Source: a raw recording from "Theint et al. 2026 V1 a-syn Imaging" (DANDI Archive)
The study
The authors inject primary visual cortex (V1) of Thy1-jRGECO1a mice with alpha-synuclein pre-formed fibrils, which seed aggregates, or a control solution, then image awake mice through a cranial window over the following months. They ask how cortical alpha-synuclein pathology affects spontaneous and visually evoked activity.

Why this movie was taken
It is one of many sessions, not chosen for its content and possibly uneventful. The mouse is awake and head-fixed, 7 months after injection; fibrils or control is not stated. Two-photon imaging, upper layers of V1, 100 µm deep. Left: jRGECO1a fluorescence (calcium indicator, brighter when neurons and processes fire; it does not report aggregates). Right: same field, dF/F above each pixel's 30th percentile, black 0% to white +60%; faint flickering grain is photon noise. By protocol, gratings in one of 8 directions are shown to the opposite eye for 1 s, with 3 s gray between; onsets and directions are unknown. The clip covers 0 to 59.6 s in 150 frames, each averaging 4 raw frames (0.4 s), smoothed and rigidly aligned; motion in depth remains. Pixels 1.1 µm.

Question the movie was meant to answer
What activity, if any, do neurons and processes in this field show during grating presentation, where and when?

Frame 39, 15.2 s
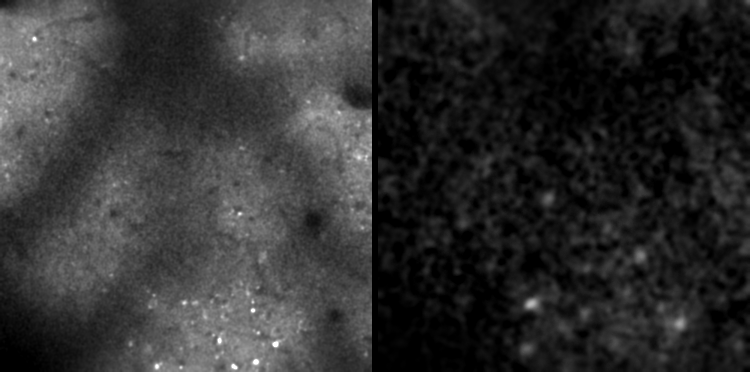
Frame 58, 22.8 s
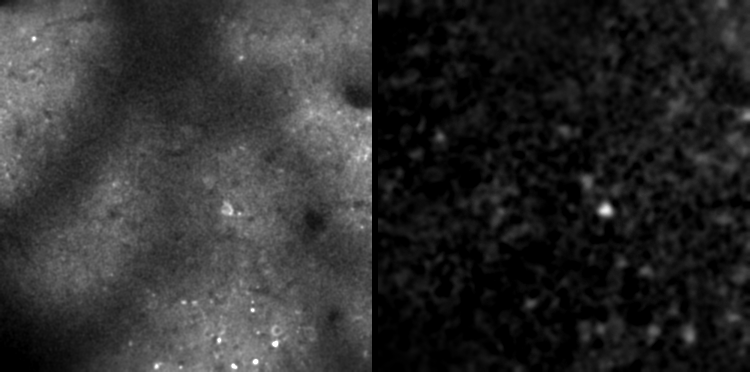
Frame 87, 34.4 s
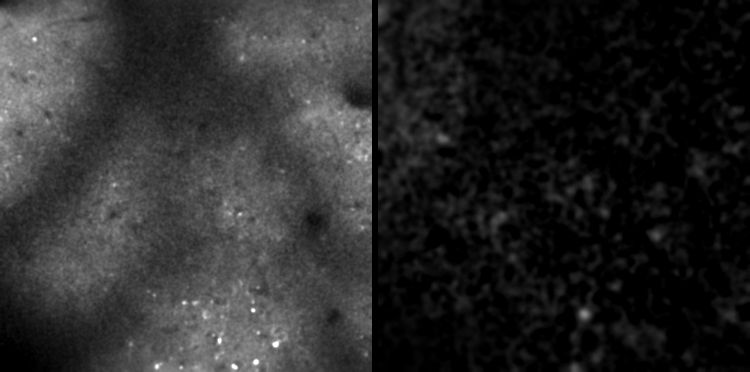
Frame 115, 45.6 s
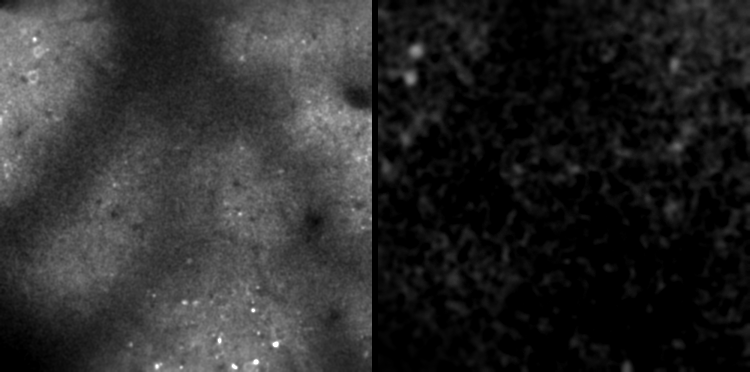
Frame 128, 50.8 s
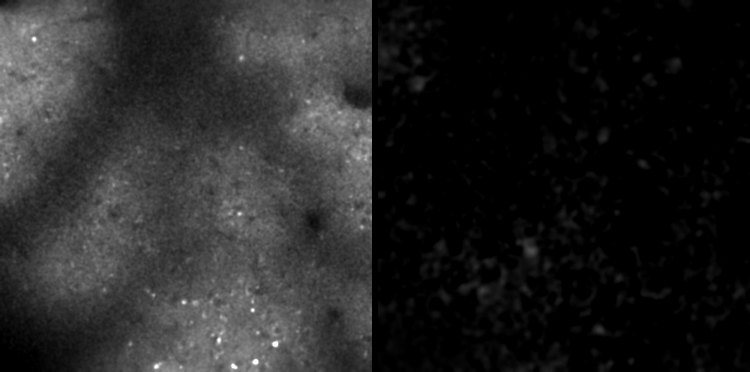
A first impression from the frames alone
A second ensemble fires late in the 4 s cycle, while the shared neuropil is quiet. Seen: the central cell is raised near 10.4-12, 22.8-24, 27, 30.8, 36 and 56 s. In the kymograph the upper right-margin site is raised at nearly the same times (about 10.5-12, 23.5, 27-28, 31, 35.6-36 and 56 s). The ring among the lower puncta joins at about 23.2, 28.0 and 35.6 s. Most of these times lie about 2.4-4 s after multiples of 4 s, when the field is at or near rest, while the neuropil peaks at 0.8-1.2 s. The notes treated these cells as keeping independent schedules; their coincidence across a large part of the field suggests one loosely shared population. Inference: they could be gray-period or OFF-responsive cells, cells suppressed by gratings that rebound, or a group linked to arousal or eye movement. The margin site also fires without the central cell (about 43, 48.4 and 58.4 s), so the coupling is partial. Some margin flashes may include local neuropil.

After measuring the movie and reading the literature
Scattered visual neurons brighten together, usually between stimuli
In one minute of imaging of a mouse's visual cortex, four chosen cells and 10 of 45 other distant sites tend to brighten together, usually late in the 4-second stimulus cycle, but what drives them is untested.

The missing tests come first: no stimulus log, behaviour, full session or black-screen session of this mouse was available, so the cause of this activity is untested.

The first reader saw a central cell, a site at the upper right margin and a ring-shaped cell flash together, late in the 4 s cycle, while the background rests. The togetherness is real but partial, the lateness is moderately supported, and the resting background is not confirmed.

The sources are cells where that can be judged: three of the four sites I followed show soma outlines, and the margin site is cut by the edge. The central and margin sites, 187 µm apart, correlate at 0.61 after neuropil subtraction; 0 of 131 time shifts match this and whole-cycle shifts reach only 0.29. In a count that leaves out the chosen cells, 10 of 45 distant sites follow the group, against at most 3 under shifts. Yet all four chosen sites are clearly active at only 1 of 7 peaks, three or more at 4 of 7, and no chosen pair passes a family-wise test.

All 7 group peaks fall at clip phase 2.8-4.0 s, in 6 of about 15 cycles, while neuropil peaks at 0.8 s. Locking is p 0.008-0.021 with three subtractions, but p 0.06 without the largest cycle and p 0.09 in the held-out members. Neuropil at the peaks is at percentiles 30-87 and uncorrelated with the group.

Focus and motion were checked. Sharpness is low at three peaks and static puncta lose 2.2% contrast at 23.2 s, but the central cell gains up to 75%. Regressing out displacement and puncta contrast leaves the main correlation at 0.58 and the phase locking intact. Displacement correlates with the group at 0.34, a hint of body movement that does not account for the coupling. Averaging to 0.4 s hides the order of firing; it would not be expected to create distant co-active somata.

Rebound or interstimulus tuning and movement or arousal remain about equally likely. The late synchronous group is absent from 0 of 5 other movies' repeats, that is, none of the five shows it; one earlier session of this mouse has neuropil-independent synchrony at an earlier phase. 

The nearest opened paper, PMC8376248, already describes co-active ensembles and interstimulus-tuned cells in awake mouse visual cortex. What is left is one more example. The source paper could not be opened, and no link to alpha-synuclein can be made.

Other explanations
1) Interstimulus-tuned, rebound or grating-suppressed cells, about 0.35 as cause. For: late phase; 12-25 of 55 sites (these include group sites) lock at lags of 2-4 s depending on subtraction; late V1 reactivation is published. Against: no event in most cycles; peak 2-3 s after the neuropil peak, later than a simple OFF response; directions unknown. 
2) Tuned responses to some directions, with onset mis-assigned, about 0.1. Against: field-wide neuropil puts the evoked response at phase 0.4-1.2 s. Needed test: stimulus log, not available. 
3) Chance overlap of hand-picked sparse cells, about 0.05 for coupling, but about 0.3-0.4 for the late bias (held-out p 0.09; leave-one-cycle-out p 0.06). 
4) Motion or focus artefact, about 0.05. For: masked sharpness at percentile 2-5 at 23.2, 35.6 and 56 s; a bright punctum beside C dims at 35.6 and 56 s; contrast of 75 static puncta is at percentile 2 at 23.2 s. Against: that change is 2.2%, and its correlation with the group is -0.21 (p 0.17), opposite in sign; shifts at most 0.3 px; C rises up to 75%; coupling survives regression of these measures. 
5) Neuropil subtraction, about 0.05. The count of late sites depends on it (12-25), the group's locking does not.

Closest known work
Nearest: PMC8376248 (opened). L2/3 of awake mouse visual cortex, gratings with static screen between; co-active ensembles tested by circular shift, and a figure caption naming neurons 'tuned to the interstimulus periods' and neurons correlated with locomotion. Same: co-active cells, interstimulus tuning, surrogate test. Differs: GCaMP6 mice, locomotion recorded, many sessions. 
PMC11015011 (opened): ensembles in V1 with activated and inactivated members and an 'interstim' cell class; orientation logged. 
PMC4537103 (opened): a brief grating flash evokes a late V1 reactivation starting hundreds of ms later and lasting about 2 s; no sparse co-active group described in the passages read. 
PMC9512619 (opened): fidgets accompany activity in up to 47% of excitatory visual-cortex neurons; behaviour filmed. 
PMC8643497 (opened): striatal alpha-synuclein fibrils raise whisking-associated correlations in S1; different area, and treatment of this mouse is unknown. 
Left as new: only that co-activity and late phase coincide in this one field; no new principle.

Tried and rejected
Went against the finding: neuropil not quiet; C not phase locked alone; no seed pair passes family-wise correction, unselected synchrony events p 0.14; held-out members' phase p 0.09, without the largest cycle p 0.06, all four seeds together at 1 of 7 peaks; no late synchronous group in 5 other movies; of the 8 best half-one partners of C, 2 drop to zero or below in half two. 
Artefact checks: no duplicate frames, 0.05% saturated pixels; drift at most 0.35 px; puncta contrast and displacement regression. 
Processing: traces came from the left panel with gamma inverted, so the right panel's baseline and display scaling play no part. Averaging 4 raw frames limits simultaneity to 0.4 s and hides order. The excerpt is 60 of 150 s, which limits cycles and could favour a chance phase. Single plane, no projection; out-of-focus light is handled only by neuropil subtraction. None of these would be expected to create co-active soma outlines over 100 µm apart. 
A common trigger phase between sessions could not be used to recover onset.

